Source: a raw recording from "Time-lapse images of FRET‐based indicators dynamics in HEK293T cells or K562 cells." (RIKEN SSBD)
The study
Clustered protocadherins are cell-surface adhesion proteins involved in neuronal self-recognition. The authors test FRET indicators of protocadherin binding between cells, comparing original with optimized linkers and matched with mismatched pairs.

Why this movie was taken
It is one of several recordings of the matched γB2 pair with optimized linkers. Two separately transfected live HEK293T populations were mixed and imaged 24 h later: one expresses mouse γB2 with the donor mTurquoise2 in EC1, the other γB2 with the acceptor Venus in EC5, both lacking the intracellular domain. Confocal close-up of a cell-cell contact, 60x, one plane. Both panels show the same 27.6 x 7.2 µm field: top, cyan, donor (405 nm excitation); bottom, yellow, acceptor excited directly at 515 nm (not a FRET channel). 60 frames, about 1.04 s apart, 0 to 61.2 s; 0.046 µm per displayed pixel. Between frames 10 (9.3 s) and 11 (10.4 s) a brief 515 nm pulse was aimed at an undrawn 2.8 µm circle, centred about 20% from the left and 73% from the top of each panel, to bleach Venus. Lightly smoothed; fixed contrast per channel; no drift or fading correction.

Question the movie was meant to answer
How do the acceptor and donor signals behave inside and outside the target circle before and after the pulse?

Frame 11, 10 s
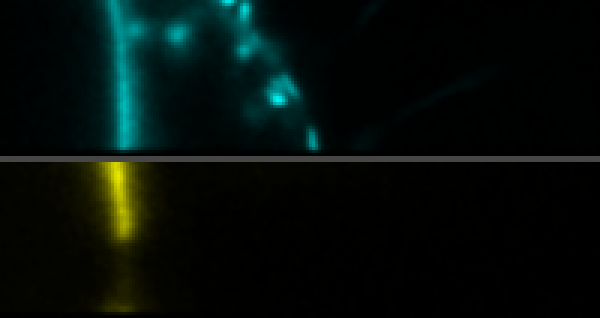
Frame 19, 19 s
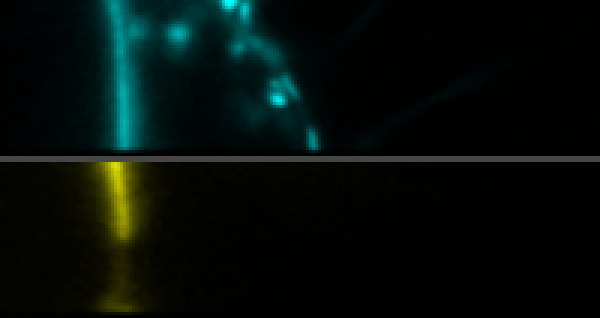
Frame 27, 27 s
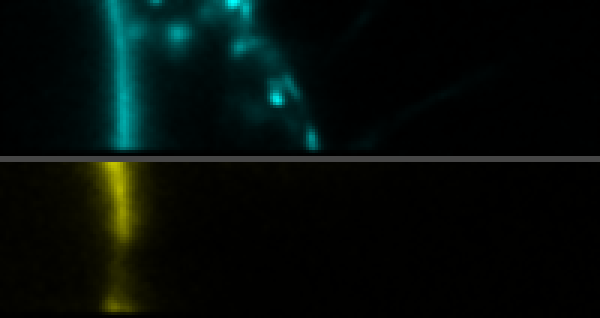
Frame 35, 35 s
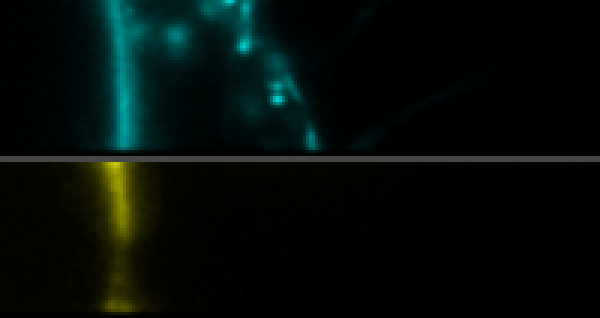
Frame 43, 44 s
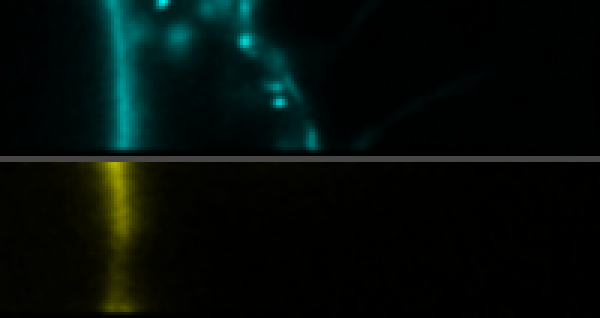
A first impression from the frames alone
A near-flat Venus plateau may hide continuing γB2 turnover, so the notes' 'barely exchanged' may be too strong. The notes' values give Venus on the far upper contact fading from about 91% to 56% of its pre-pulse level after the pulse, while the patch rises from 14% to 24% and the line inside it from 12% to 15%. Under the same imaging light, a sealed patch should have faded by about 40%. As a ratio to the upper contact, the patch goes from about 15% to 43% and the line from about 13% to 27%. Holding level under steady bleaching implies continued supply of fluorescent Venus: exchange, delivery of acceptor γB2, or return from a dark state. The still-visible edge argues against free diffusion along the line, but not against slow exchange or supply from membrane beside it. The correction assumes that the residual signal bleaches like the upper contact and that background is negligible, which the movie does not show.

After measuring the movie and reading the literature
Bleached Venus refills beside the contact line
In 1 of 6 movies the bleached acceptor clearly and steadily regained light while its contact stayed still, but that light lay about a quarter of a micrometre towards the acceptor cell, and in 4 of the 5 other movies there was almost no continued refilling, so this is weak evidence that γB2 bonds themselves turn over.

The tests that would name the source of the refill, fixed cells, sparse imaging and depth, are not available here. What follows is what the pixels show.

The first reader argued that a nearly level bleached patch, in light that keeps fading everything else, must be receiving fresh Venus. For this movie that is right. The unbleached contact falls from 0.90 to 0.53 of its starting level while the middle of the bleached stretch rises from about 0.10 to 0.17. The rise is absolute (0.0067 +/- 0.0006 per 10 s), so fixed background alone cannot make it. The bright bottom patch is the rim of the bleach circle and is a poor witness.

The refill is not centred on the contact. Just after the pulse the residue sits on the old line. By the end the Venus centre lies 0.2-0.28 um nearer the acceptor cell, while the donor line stays nearly still. Both flanks were bleached equally, yet the acceptor-side flank goes from 0.123 to 0.282 and the donor-side flank only from 0.119 to 0.133. The gain peaks in the same place in 17 of 18 rows. Symmetric smoothing or fixed contrast would not produce this. The offset is below the optical resolution, and a second check went against me: the data do not say whether Venus on the line itself faded or was partly renewed, because several decompositions fit and a single shifted line fits too. The line peak did rise, from 0.109 to 0.165.

The other movies narrow the claim. A small jump in the first 3-4 s occurs in all six, most like Venus leaving a reversible dark state, a published artefact. Continued refilling is strong in main and in one movie whose contact moves. In the other four the supply is 0-0.0004 per second against 0.0024, with two slopes slightly above zero. A weak bias to the acceptor side appears in three of those four and not in the fourth. All are matched γB2, so nothing is shown about mismatched pairs.

My reading is that little γB2 is exchanged within most contacts over a minute, and that in this cell acceptor not locked in the imaged stretch moves in beside it. A tilted contact refilled from out of plane remains possible.

The source paper's Fig 2d caption describes Venus traces over time, but no passage read analyses recovery. The nearest study opened finds LI-cadherin fully mobile in HEK293 contacts; mixed mobile and immobile pools are known for E-cadherin. What is left as new is a rough estimate for γB2 and one displaced refill.

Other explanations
1. Turnover of γB2 within the adhesive line (reader's main reading): absolute rise and rise of the peak fit it; displaced gain and near-zero supply in 4 of 5 others do not. About 12% as main cause.
2. Tilted contact sheet, refilled from out of plane: wide line and 300 um pinhole fit it; it is not separable without z. This would be slow lateral mobility within the contact. About 20%.
3. Venus membrane locally peeling or moving in the bleached stretch: a rigid shift fits the shape well, but movement alone cannot double the amplitude, and the unbleached Venus moves only about 0.2-0.35 px. About 7%, as a contributor.
4. Dark-state return alone: explains the jump; the slow part should be centred on the line and present in all movies. About 4% for the slow part.
5. Static or bleach-resistant background: excluded in main as sole cause by the absolute rise, but can make the small positive ratio slopes in other2 and other6. About 2% for main.
6. Spread along the line from the rims: explains the bottom patch and edge softening, not the uniform mid-zone rise.

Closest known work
Nearest: PMC3478510 (opened): LI-cadherin-YFP in HEK293 contacts, corrected for acquisition bleaching, recovers fully in minutes, D about 0.124 um2/s. Same assay type and host cell; different protein, opposite outcome to the weak γB2 refilling.
PMC8593154 (opened): same experiment, plots Venus, no recovery analysis found.
PMC11830823 (opened): γB4 without intracellular domain forms ordered arrays at HEK293 contacts; a possible reason for low exchange, no FRAP passage found.
PMC4728362 (opened): mobile and immobile, adhesive and non-adhesive E-cadherin pools by FRAP.
PMC4169462 (opened): reversible dark states give false fast recovery and over-correction.
PMC3415426, PMC4446327 (listing only): correcting FRAP for acquisition bleaching.
PMC3847041 (opened by keyword): N-cadherin FRET reporter; no FRAP passage found.
Left as new: a rough γB2 supply estimate in six movies and the displaced gain in one.

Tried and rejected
Fixed in-circle mask mixed edges; replaced by centre-only profiles. Flank subtraction gave similar numbers. My first claim that the on-line component fades while a displaced one grows is withdrawn: the split depends on the assumed component. My claim of a side bias in main only is also narrowed: smaller same-side bias exists in other movies. Donor requenching was not used: about 1% expected (inference), below donor fading. Searches for protocadherin FRAP found no such measurement; not exhaustive. Processing: the Gaussian smoothing is symmetric and contrast fixed and linear, so neither shifts a line or makes a rise; few Venus pixels reach display maximum (0.28% in frame 1). Row and time averaging could mix structures, but the gain peaks at the same place in nearly every row.

